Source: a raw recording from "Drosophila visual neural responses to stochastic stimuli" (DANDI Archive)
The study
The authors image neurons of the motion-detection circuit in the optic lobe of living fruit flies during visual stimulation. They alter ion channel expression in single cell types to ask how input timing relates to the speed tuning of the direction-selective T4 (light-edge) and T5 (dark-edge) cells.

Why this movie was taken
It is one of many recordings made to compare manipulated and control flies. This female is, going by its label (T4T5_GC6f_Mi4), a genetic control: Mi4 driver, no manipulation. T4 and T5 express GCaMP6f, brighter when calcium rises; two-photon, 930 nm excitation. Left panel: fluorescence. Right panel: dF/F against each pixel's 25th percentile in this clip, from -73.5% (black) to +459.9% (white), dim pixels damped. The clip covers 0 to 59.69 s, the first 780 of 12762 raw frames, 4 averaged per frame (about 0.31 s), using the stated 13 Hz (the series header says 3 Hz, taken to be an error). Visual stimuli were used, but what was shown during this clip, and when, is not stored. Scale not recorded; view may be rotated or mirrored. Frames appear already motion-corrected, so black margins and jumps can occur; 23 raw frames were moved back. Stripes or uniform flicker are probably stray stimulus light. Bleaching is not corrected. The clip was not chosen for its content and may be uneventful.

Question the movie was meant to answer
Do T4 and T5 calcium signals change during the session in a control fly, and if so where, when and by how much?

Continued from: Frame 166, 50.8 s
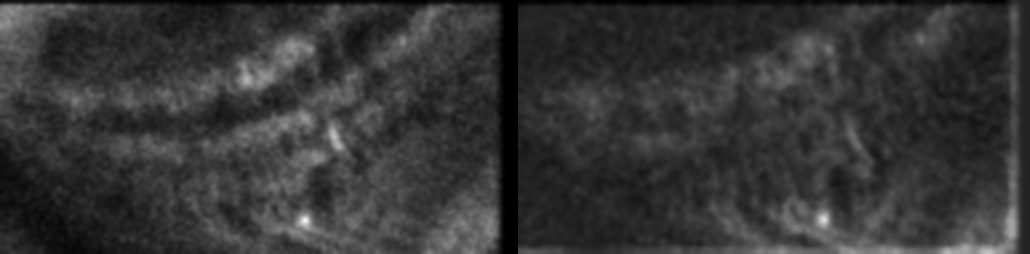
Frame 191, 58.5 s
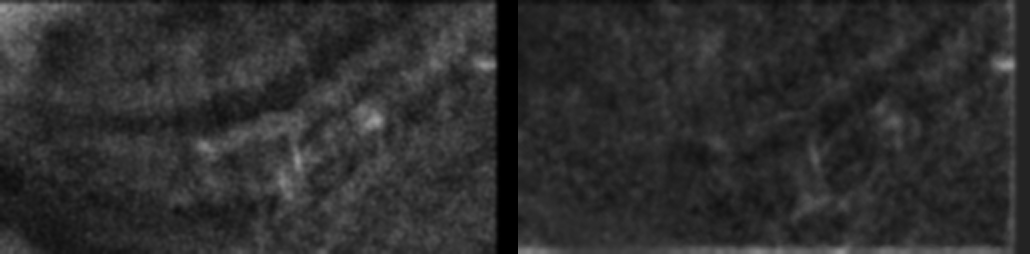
T4/T5 neurites settle to rest for about three seconds, then show weak local activity without a travelling front. The slender process seen at 50.8 s is nearly gone by 52.0 s, when the compact spot is weaker, and by 53.2 s both have disappeared. From 53.2 to 56.0 s the bands remain in view but dF/F is almost uniformly near baseline, and the stray background light is at its lowest, so the display is probably dark.

The background begins to brighten again at about 56.6 s. At 57.2 s a moderate cluster rises in the outer bands, peaking at 57.5 s, with a fainter branching strand beside it. At 58.5 s the cluster is dimmer but near the same place, while the strand is thinner and sharper. Similar branched strands in this part of the outer bands appeared from 8.3 and 32.6 s, each time within about a second of the background starting to brighten and two seconds before a travelling response. They may therefore be neurites that respond to an early part of the bright stimulus, although the changed band texture means a repeatable tissue movement could contribute.

A fifth pass would be due near 59 s. A small focus at the edge of the view might be its start, or only an edge effect of motion correction.

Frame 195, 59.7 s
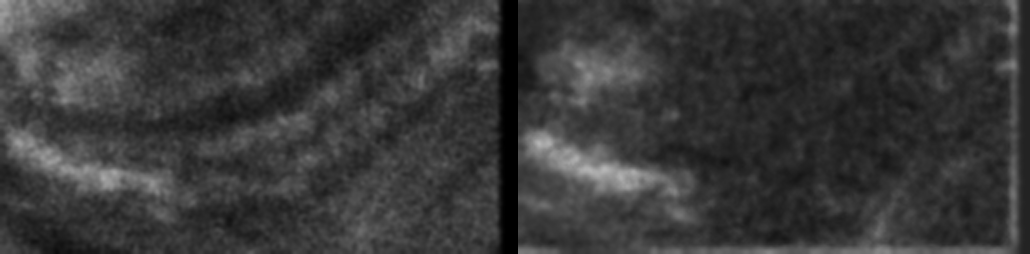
T4/T5 neurites begin a fifth strong response, on the schedule predicted from earlier passes. The previous cluster and strand fade by 58.8 to 59.1 s, and calcium rises faintly at one end of the outer bands at 59.1 s. By 59.4 s a compact focus there is high on the dF/F scale, with a dimmer trail ahead. By 59.7 s that focus has weakened in place while a strong strip extends along the band and a broad patch rises across the gap. Recruitment ahead of a declining start again fits an edge or bar entering successive columns, and tissue sliding would not produce it. The edge focus suspected at 58.5 s lies at the opposite side and fades, so it was not the start.

This response starts at the end and in the deeper outer band where the first two began, not where the third and fourth did, and its patch across the gap again lies away from the gap. The stimulus therefore seems to have returned to its first direction, and because the stray background light is rising, probably as a bright edge acting on T4. Five onsets about 12 s apart, with quiet intervals between, strongly suggest repeated stimulation that cycles through two directions and two contrasts. The clip ends before this response's full course is visible, and the stimulus itself remains unrecorded.

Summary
T4 and T5 compute the direction of light and dark edges from differently timed inputs. Their calcium, reported by GCaMP6f, rises when their preferred motion crosses their part of the visual map. In this control fly the neurites were mostly near rest, with weak local signals until about 10 s. Strong responses then began at about 10.5, 22.8, 34.5, 46.8 and 59.1 to 59.4 s. The first two travelled one way along the bands; the third and fourth travelled the opposite way; the fifth started like the first two as the clip ended. In each, new neurites lit up ahead while those behind dimmed in place, usually within a second, and the front crossed about two thirds of the view in roughly 2 s. Direction also set depth: one direction recruited the deeper outer band and the far side of the region across the gap, the other recruited the two strips flanking the gap. A uniform background, probably stray display light, rose around the first, third and fifth responses and fell around the second and fourth. Bright and dark edges shown in two opposite directions are the likeliest cause, the bright ones acting mainly on T4 and the dark ones on T5. The depth switch suggests that both regions are lobula plate, with direction-sorted layers on each side of the gap.

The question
Answered for this clip, which covers only the first 6% of frames. T4/T5 calcium clearly changes in five episodes about 12 s apart, on both sides of the gap. Dim, nearly uniform dF/F at 0.0 s contrasts with strong foci at 35.7 and 48.0 s and the new onset at 59.7 s. Peaks saturate the display, so reach about +460% or more, while resting neuropil stays near baseline. Part of the slow, uniform dF/F change is stray light, and focus shifts make weaker signals and exact amplitudes uncertain. Two other control flies show the same rises and falls of background at nearly the same times, and at least one shows the same reversal of travel, supporting a shared stimulus sequence. The assignment to T4 or T5 is inferred, true stimulus directions and speed are unknown, and nothing here tests an effect of manipulating Mi4.

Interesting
1. Travel reverses between the second and third responses, and the active depth changes with it. In other flies T4/T5 axons are sorted by preferred direction into four lobula plate layers (PMC5582866). Two layers active together would fit motion oblique to the cardinal axes, since diagonal motion recruits the regions of both component directions (PMC5047565). Confidence is high for the reversal and depth switch, moderate for the layer identity. Known stimulus directions and layer-specific drivers would test it.

2. The same depths respond when the display seems to brighten and when it seems to darken, as expected where T4 and T5 share layers. Between the third and fourth passes, which run the same way, the region across the gap grows much stronger. Confidence is moderate for the contrast assignment and low for a T4/T5 strength difference, because focus shifts. T4- or T5-specific drivers would settle it.

3. Weak branched strands reappear in the same part of the outer bands at about 8.3, 32.6 and 57.2 s, soon after each brightening begins and before the front arrives. Other local activity follows some fronts, including a slender process at 15 to 20 s and terminals peaking at 49.5 s. These could be responses to early or late stimulus features, spontaneous activity or repeatable tissue movement. Confidence is low. A calcium-insensitive reference fluorophore and a logged stimulus would separate them.

